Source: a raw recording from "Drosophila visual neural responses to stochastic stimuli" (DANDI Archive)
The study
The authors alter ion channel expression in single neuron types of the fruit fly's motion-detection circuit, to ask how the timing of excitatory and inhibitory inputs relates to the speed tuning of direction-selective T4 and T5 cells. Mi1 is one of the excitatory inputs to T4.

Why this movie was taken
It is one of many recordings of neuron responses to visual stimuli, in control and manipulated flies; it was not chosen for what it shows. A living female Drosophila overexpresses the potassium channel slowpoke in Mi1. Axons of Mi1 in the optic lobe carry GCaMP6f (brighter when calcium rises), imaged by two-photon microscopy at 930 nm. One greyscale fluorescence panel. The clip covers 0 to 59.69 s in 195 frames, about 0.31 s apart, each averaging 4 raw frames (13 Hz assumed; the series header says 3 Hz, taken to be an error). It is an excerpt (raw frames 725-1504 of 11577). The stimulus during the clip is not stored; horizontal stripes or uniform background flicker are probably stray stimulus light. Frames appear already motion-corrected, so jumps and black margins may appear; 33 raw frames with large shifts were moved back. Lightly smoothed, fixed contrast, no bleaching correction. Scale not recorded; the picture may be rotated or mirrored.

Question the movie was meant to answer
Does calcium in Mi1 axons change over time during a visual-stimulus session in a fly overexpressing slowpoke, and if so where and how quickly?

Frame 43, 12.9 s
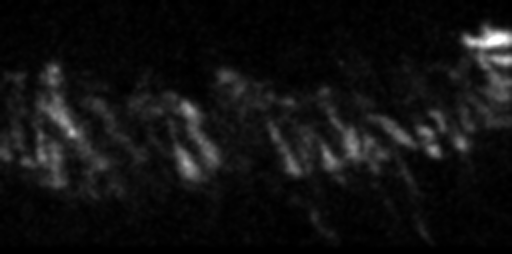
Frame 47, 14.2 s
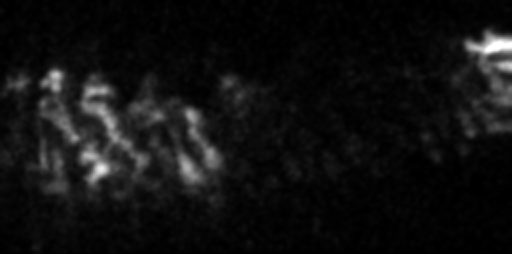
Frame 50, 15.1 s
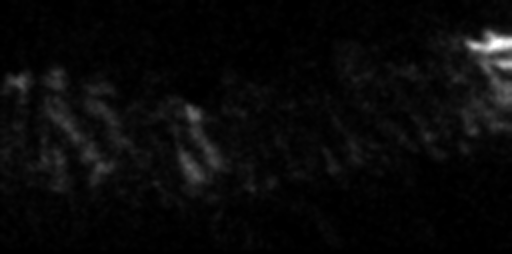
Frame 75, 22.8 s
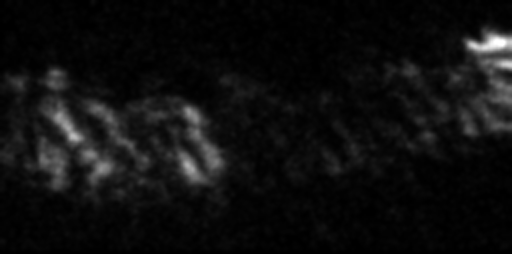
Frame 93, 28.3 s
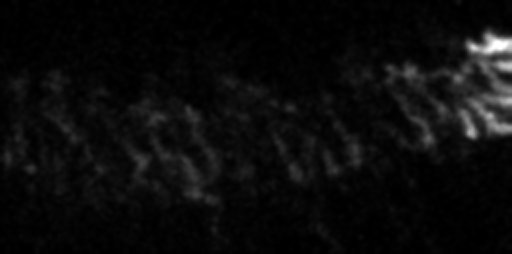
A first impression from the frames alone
A column holds calcium on the second pass of an apparently repeated sequence but not on the first. Seen: matching waves lie about 39 s apart, and some quieter moments match at the same lag. The mid-band pair dominates at both 0.0 and 39.1 s, and the pattern at 3.4 s resembles that at 42.5 s. If the sequence repeats, 10.2-12.9 s corresponds to about 49.3-52.0 s. In the first pass the outer neighbour is bright and this column is weak. In the second pass this column and its lower swelling are among the brightest. It is not simply out of focus in the first pass, since it is sharp and bright at 4.9 and 14.2 s. Inference: its sustained gain, adaptation state or input changed while its wave response remained. A stimulus that differs between passes would also explain it.

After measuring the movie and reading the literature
A fly visual column's resting calcium wanders between sweeps
In one fly, one visual column was about twice as bright before the second of two matching sweeps of activity as before the first, while its response to the sweep itself was unchanged; it also brightened elsewhere in the first cycle, so this looks like slow wandering of calcium and not a lasting change in gain, though what the screen showed between sweeps is unknown.

Mi1 neurons carry brightness increases to the motion detector T4, one per column of the eye's map. In this fly, which overexpresses slowpoke in Mi1, six calcium waves cross the map, as expected if light edges sweep the screen (inference). The claim was that the sequence repeats after 39 s and that one column holds calcium on the second pass but not the first.

What cannot be tested comes first. The stimulus between waves is not stored, no third pass falls in the clip, none of the five other movies shows these waves, and the only control is too dim. The case is 1 column in 1 fly, compared once.

The waves do repeat: 2 of 2 testable pairs match at 127 frames. The column difference is also real. Before the second wave of each pair its swelling sits at 0.29 of wave height in the first pass and 0.62 in the second, while wave height barely changes over six waves. Other columns move the opposite way; the mid-band pair falls from 0.59 to 0.18.

The contrast is less special than stated. Between-wave maxima of this column in the six intervals are 0.25, 0.43, 0.71, 0.34, 0.44 and 0.74 of wave height: the first cycle contains a nearly equal, shorter rise. A lasting gain change does not fit, because the column is dim just before its second-pass rise and its wave response is constant. Slow, local wandering of calcium fits best, at about even odds.

Several measurements limit that reading. Pooled over nine regions, matched intervals are somewhat more alike than most others (ranks 2 of 10, 1 of 15, 5 of 15), and lag 127 is the best of the lags tested for the whole field, so part of the between-wave signal probably follows the stimulus. In this column the compared interval shows no such match (ranks 7 of 10, 10 of 15). Neighbours co-vary: 0.63 between this column and the outer one, 0.34 on average for adjacent regions, 0.07 for distant ones. The section also drifts, bringing a diagonal process into this column. Drift cannot make a rise within three frames without image movement, but may enlarge the difference. It is a single plane, and averaging four raw frames cannot create changes lasting seconds.

The source paper could not be opened. The nearest paper opened shows stimulus-locked, averaged Mi1 plateaus; others show fixed differences among Tm9 columns and drug-raised tonic calcium in L2. Left as new is only a single-column, single-fly difference. Its cause is untested, including any role of slowpoke. Switching plateaus remain possible but weak: only 12 of 23 raised episodes lasted to the next wave. The full recording with a stimulus log would decide.

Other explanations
1. The stimulus between waves differs, or is seen differently after eye movement (about 25%). For: no log; weak whole-field locking shows the intervals are not empty of drive; adjacent regions co-vary. Against: wave timing matches; no stray-light change before frame 179, though dim stimuli would leave none.
2. Focal drift exposes a different, tonically active neurite (about 15% as main cause; probable contributor to size). For: bridge and drifting plane index; column top does not take part. Against: onset in about 3 frames without shift; plane index versus swelling r = 0.12 between waves; brightening at frames 70-77 before most of the drift.
3. Lasting gain or adaptation change between passes (under 5%). Against: constant wave peaks; back at 0.07 of peak in frames 151-159, just before the rise.
4. Bleaching, saturation, splicing, projection or averaging (under 2%). It is a single plane, no projection. Averaging 4 raw frames only blurs 0.3 s. Up to 0.1% of pixels saturate. No black margin in the compared frames. Excerpting could matter only by hiding later repeats.
5. Two-state plateau: see novel case.

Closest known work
Nearest opened: PMC13211874 (passages). Same: Mi1, GCaMP6f, sustained plateau after light onset, gain limited by C2 feedback. Differs: stimulus-locked and averaged. Left as new: one column whose between-wave calcium differs twofold before two matching waves at constant wave height.
PMC10882054 (passages opened): Tm9 columns differ in response and wiring; fixed differences between cells, not one column changing over time.
PMC7485980 (passages opened): serotonin raises tonic calcium in L2; drug-driven, other cell type.
PMC10522332 (passages opened): averaged responses; nothing like this in the passages read.
PMC8371135: found, not opened.
Ten searches found no report of this; the index is limited and misses well-known Mi1 work.

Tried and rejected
Lasting gain change. Rigid motion. Bleaching or saturation. Per-column lag-127 correlation (col2 0.75-0.80) is near the 90th percentile of other lags, so it proves neither repetition nor its absence. My own earlier statements that matched intervals are no more alike than others, that columns fluctuate independently, and that waves end raised states were too strong and are withdrawn after checks: the before-wave-1 and before-wave-5 intervals were the most alike of 15 pairs (0.69; 0.26 after removing the shared time course). Bimodality. Other movies (different stimulus) and control (too dim).

